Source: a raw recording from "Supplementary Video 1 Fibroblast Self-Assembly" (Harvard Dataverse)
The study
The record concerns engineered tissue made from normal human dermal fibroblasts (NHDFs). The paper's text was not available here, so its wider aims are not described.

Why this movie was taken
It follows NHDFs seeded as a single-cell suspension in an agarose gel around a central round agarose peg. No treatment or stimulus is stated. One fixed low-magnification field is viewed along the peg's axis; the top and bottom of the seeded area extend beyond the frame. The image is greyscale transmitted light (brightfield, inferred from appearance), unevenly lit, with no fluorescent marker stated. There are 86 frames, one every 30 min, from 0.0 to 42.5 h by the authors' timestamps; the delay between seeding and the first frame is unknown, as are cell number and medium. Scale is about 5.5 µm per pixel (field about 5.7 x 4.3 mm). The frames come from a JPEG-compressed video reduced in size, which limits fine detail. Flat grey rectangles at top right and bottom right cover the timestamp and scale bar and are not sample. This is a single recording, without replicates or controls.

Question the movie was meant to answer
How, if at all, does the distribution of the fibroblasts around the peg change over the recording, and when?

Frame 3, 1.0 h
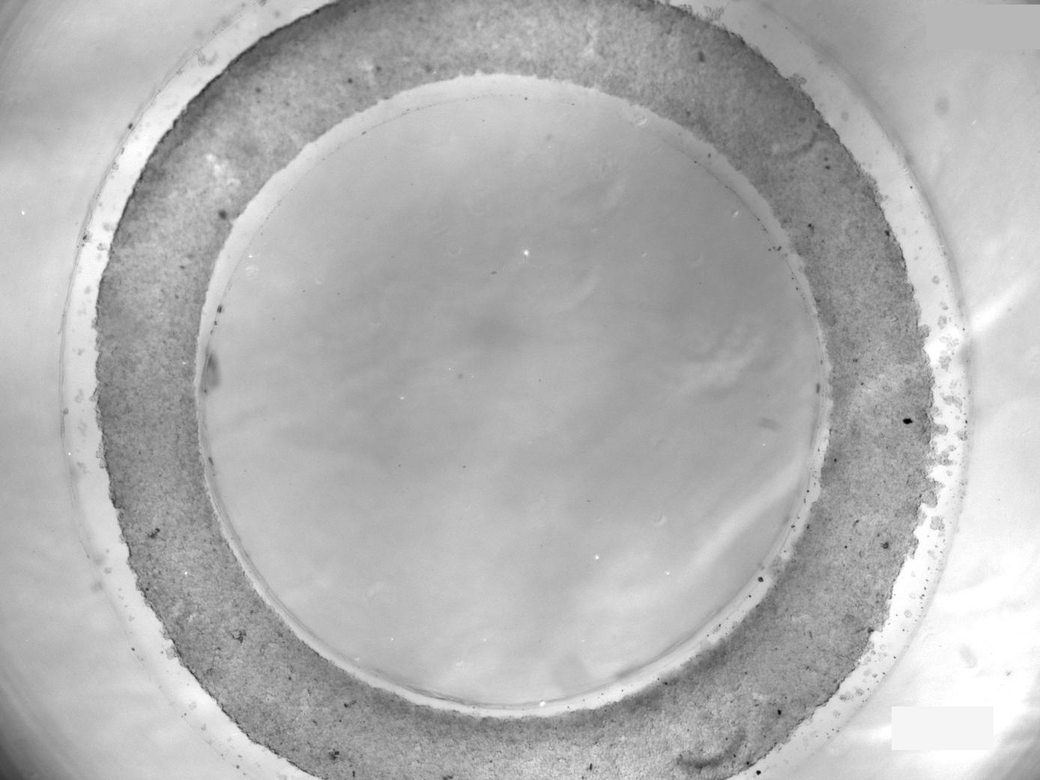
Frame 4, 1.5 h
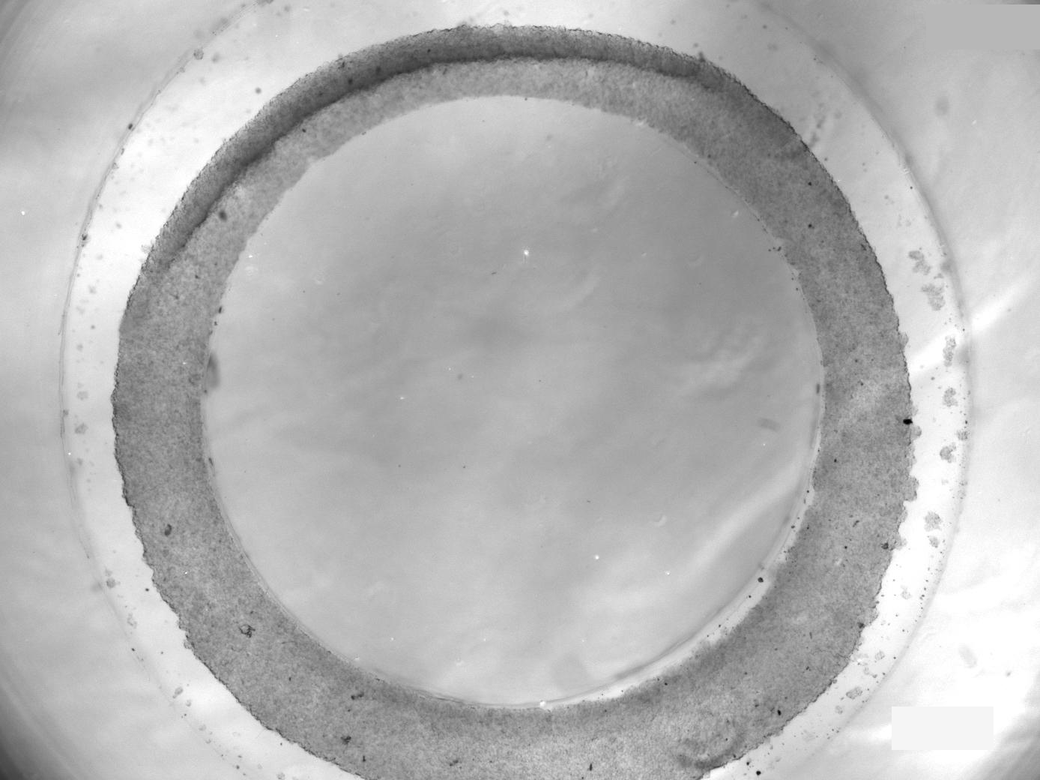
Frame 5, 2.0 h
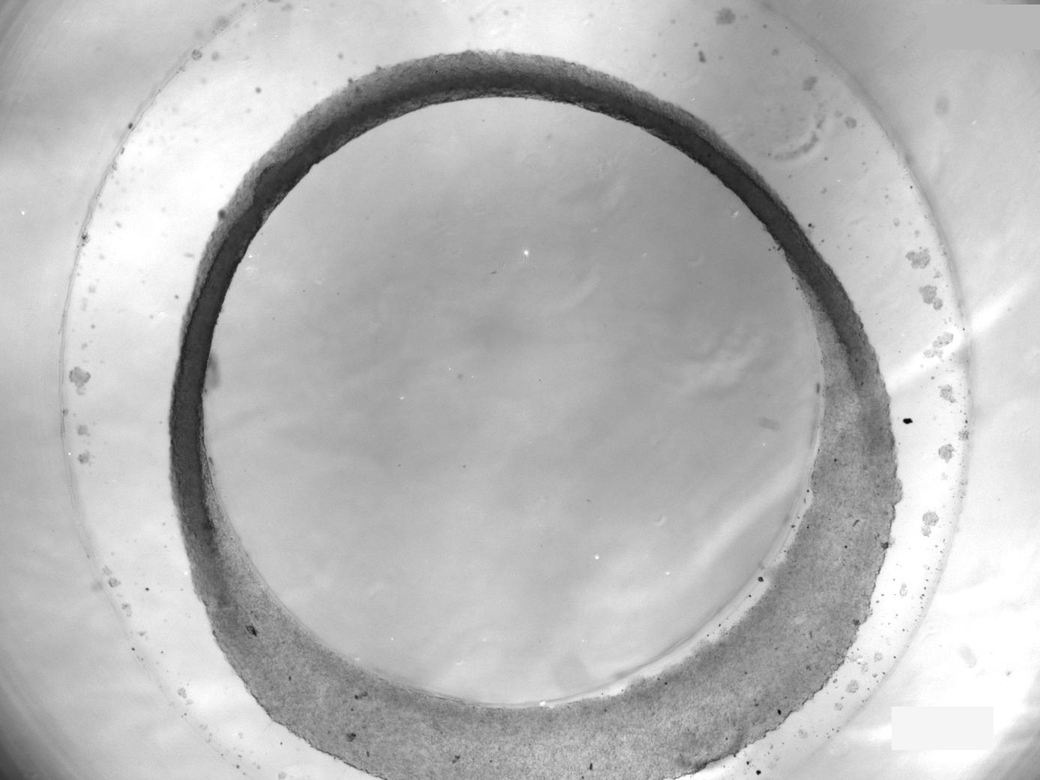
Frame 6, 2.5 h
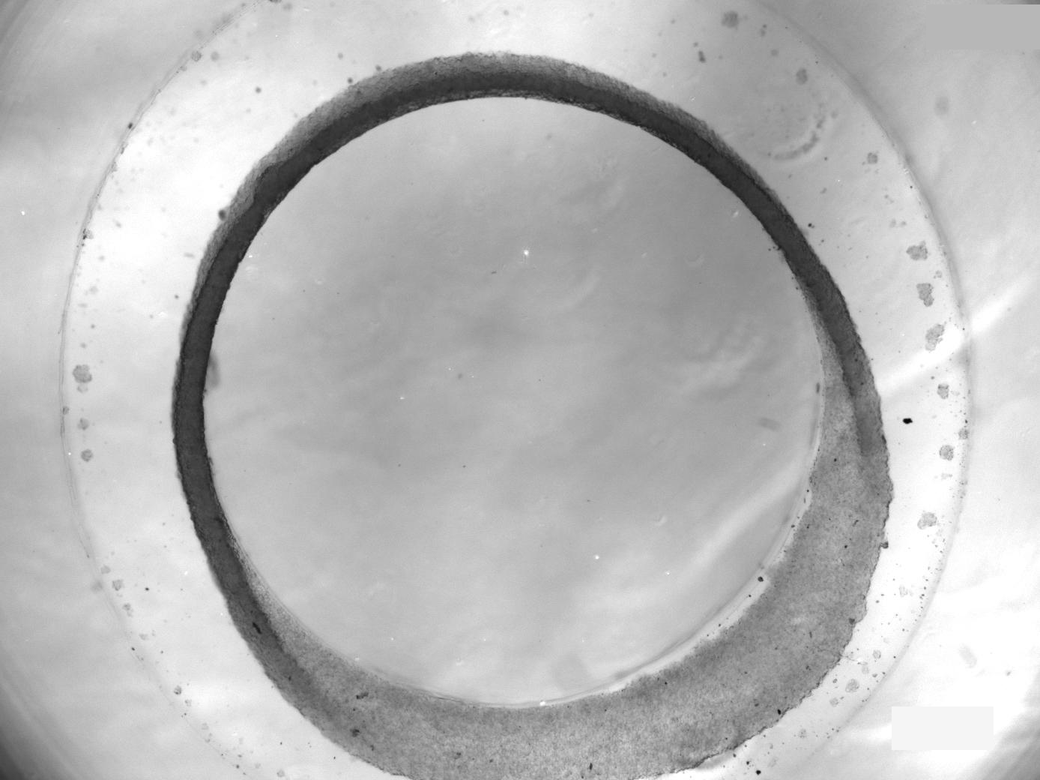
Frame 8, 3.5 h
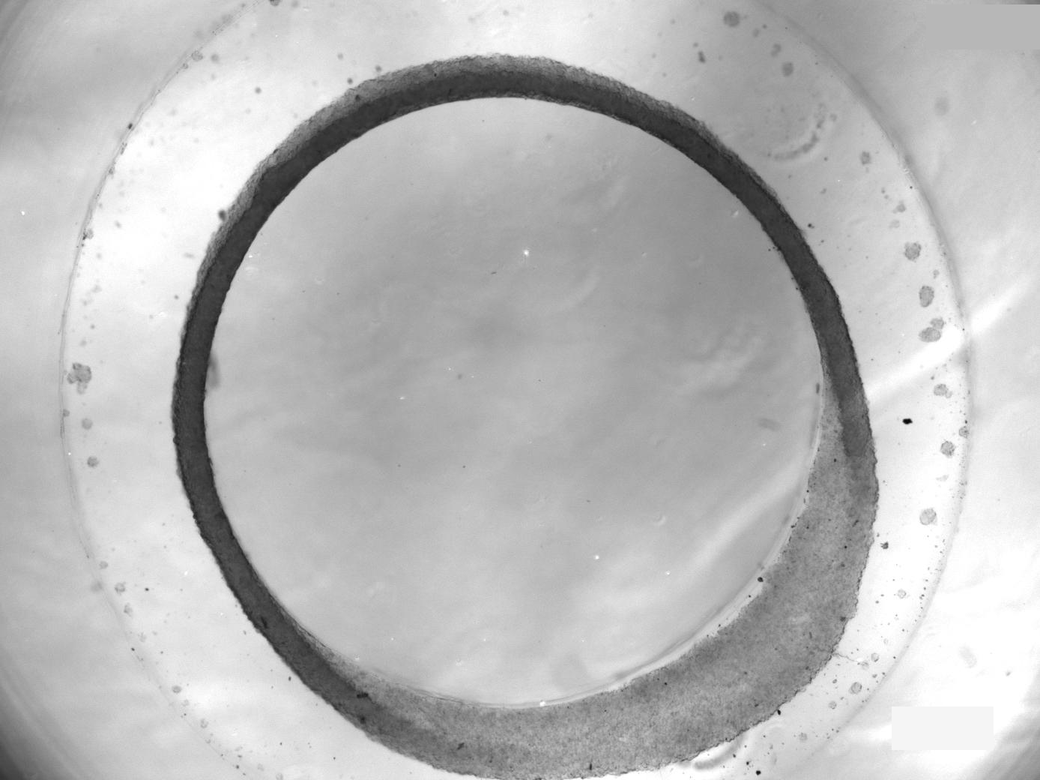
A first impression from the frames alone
Fibroblast sheet collapses by a travelling fold, not by uniform shrinkage. Seen: a dark outer strip ending in a crease appears at the upper left and top at 1.5 h. By 2.0 h much of the ring is a narrow dark cord that tapers into a pale, unfolded sheet. The two cord-sheet transitions then move around the peg at unequal speeds and nearly stall by 8.5 h at the lower right. Known: contractile fibroblasts in peg moulds form rings under hoop tension. Inference: the collapse behaves like a nucleated mechanical front. Folded tissue may tip its neighbour over through cell-cell junctions, or uneven seeding may set the order. A self-propagating front would mean that the final ring depends on where folding starts.

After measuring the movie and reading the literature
Fibroblast ring folds up from one side
In one recording, a flat ring of human skin fibroblasts first shrinks all round, then collapses into a dark cord on its central peg, starting on one side, and the two ends of the cord creep around the ring at falling speed towards the opposite side; what sets the starting side is untested.

What sets the order of folding could not be tested here: there is one ring, no side view and no perturbation, and the match between starting asymmetry and fold order is not significant when tested by rotation. What can be seen is clear.

During the first hour the fibroblasts behave as one contractile sheet. Wherever both edges are in view the annulus narrows from about 0.8 to about 0.55-0.65 mm, without a crease. At 1.5 h a denser strip with a sharp inner crease lies along the upper left and top. Half an hour later over half of the ring is a narrow dark cord. Radially integrated optical density stays within 10% at 230 of 230 angles across the main collapse, so tissue is piled up or tilted, not lost. Because this is a projection, a sheet standing against the peg would darken in the same way; the crease and the overlapping flap favour a fold.

In this one ring, both of its cord-sheet boundaries then move towards the lower right and slow. From 2 h the left slows from about 1.3 to about 0.1 mm/h, the right from 0.2-0.3 to about 0.1, with jumps at some cut-offs and a small late rise. The unfolded gap falls from 155 degrees at 2 h to 52 at 8.5 h. On the right, 97 of 99 patches that were clearly moving inward shifted at most 1 degree sideways per frame; on the left 29 of 32 did, but only half showed none. The boundary thus passes through tissue, most securely on the right. About 150 degrees of collapse fall within a single frame interval, and the last sector condenses slowly until 25-30 h without a clear sweep.

My preferred account, at about even odds, is an unevenly seeded annulus under hoop tension whose outer tissue folds once the inner edge meets the peg. Cells were lopsided at the start along an axis (258 degrees) near that of earliest folding (241), and the outline is flattened but never concave at the transitions. However, other starting measures point 46-54 degrees away, and equal matches arise in 14-18% of rotations. Independent local timing and a self-propagating front both remain possible.

The record states contraction and tension, not a fold; the source paper could not be opened. The nearest opened paper, PMC8981917, describes the same kind of ring without fold dynamics in the passages read. Travelling furrows (PMC9187723) and edge-first buckling (PMC6018151) are known. Tilting wells deliberately, or cutting the ring into sectors, with imaging every minute and from the side, would decide.

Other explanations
1. Self-propagating (nucleated) front. For: the boundary passes through tissue that hardly moves sideways; a tongue-shaped crease advances into pale sheet; the outer edge moves faster near the right front (about 240 um/h at 0-10 deg against 52 at 40-50 deg, third interval listed in a check is not a control for global decay). Against: speed falls about eightfold or more on the left, the last sector is never clearly swept, and a smooth gradient of independent fold times would look the same. The test, separating sectors, cannot be run. As main cause about 15%.
2. Moving contact point of a taut rim (geometry): the point where the rim lifts off the cord slides towards the shrinking bulge. For: flattened, never concave outline. Against: the crease is inside the sheet and the outline is not straight. About 35% as contributor, compatible with the best explanation.
3. Independent local timing from seeding density, no mechanical coupling. Not excluded by this movie. Integrated OD at 1 h does not predict time to dark cord (rho -0.14 to -0.19) and fits the width time only moderately, with more OD later (0.48). About 25%.
4. Tilting or stacking without a fold: a sheet standing up against the peg and seen edge-on would also darken with constant integrated OD. The sharp crease and overlapping flap end favour a fold; side view needed. About 10%.
5. Drift, splice or focus artefact: no sign. Under 2%.
Rivals 2 and 4 can combine with others, so the figures do not sum to 100.

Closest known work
NEAREST OPENED: PMC8981917 (passages): same group, NHDF rings in agarose wells with a 5 mm peg and 0.75 mm trough. Same: non-adhesive peg, self-assembly, circumferential tension. Differs: the passages returned describe no fold, front or directional collapse. LEFT AS NEW, in the papers opened: the timed, one-sided fold with two slowing boundaries, in one ring.
PMC9187723 (passages): Drosophila ventral furrow starts mid-embryo and propagates to the poles though myosin forms no wave. Same: a fold that travels without a travelling signal. Differs: embryo epithelium.
PMC6018151 (passages): contractile actomyosin sheets contract from the edge inward, then buckle at the periphery. Differs: cell-free, folds perpendicular to the edge, no peg.
PMC13274700 (passages): detaching fibroblast sheets peel from the edge and contract; about 10% roll up or fold. Differs: no ring, rolling treated as a nuisance.
PMC6429709 (passages): gingival fibroblast toroids, compact by 24 h; no fold in the passages.
PMC6308197 (rods) and PMC13756348 (cell rings): passages, no fold dynamics.
PMC3084067 (Youssef 2011) and PMC2949232 (Livoti 2010), cited in a check, could not be opened: early Morgan-group work remains a gap.

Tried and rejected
Drift, splices, repeated frames: none. Cells moving round the ring as cause of front motion: mostly no sideways motion, weaker at the left front. Tracking between 1.0 and 1.5 h: too poorly correlated in many patches to use. Integrated OD as sole predictor of fold time: weak and inconsistent. Inner contact as sole trigger: rho 0.4-0.55, no better than rotated data. Seeding asymmetry as a proven cause: rejected, as rotated data match as well in 14-18% of cases. Integrated OD as a mass measure over tens of hours: rejected, since it rises late in the unfolded sector (309 to 411 at 45 deg, 8.5-25 h); used only across collapse steps. A strictly straight taut rim: not met.

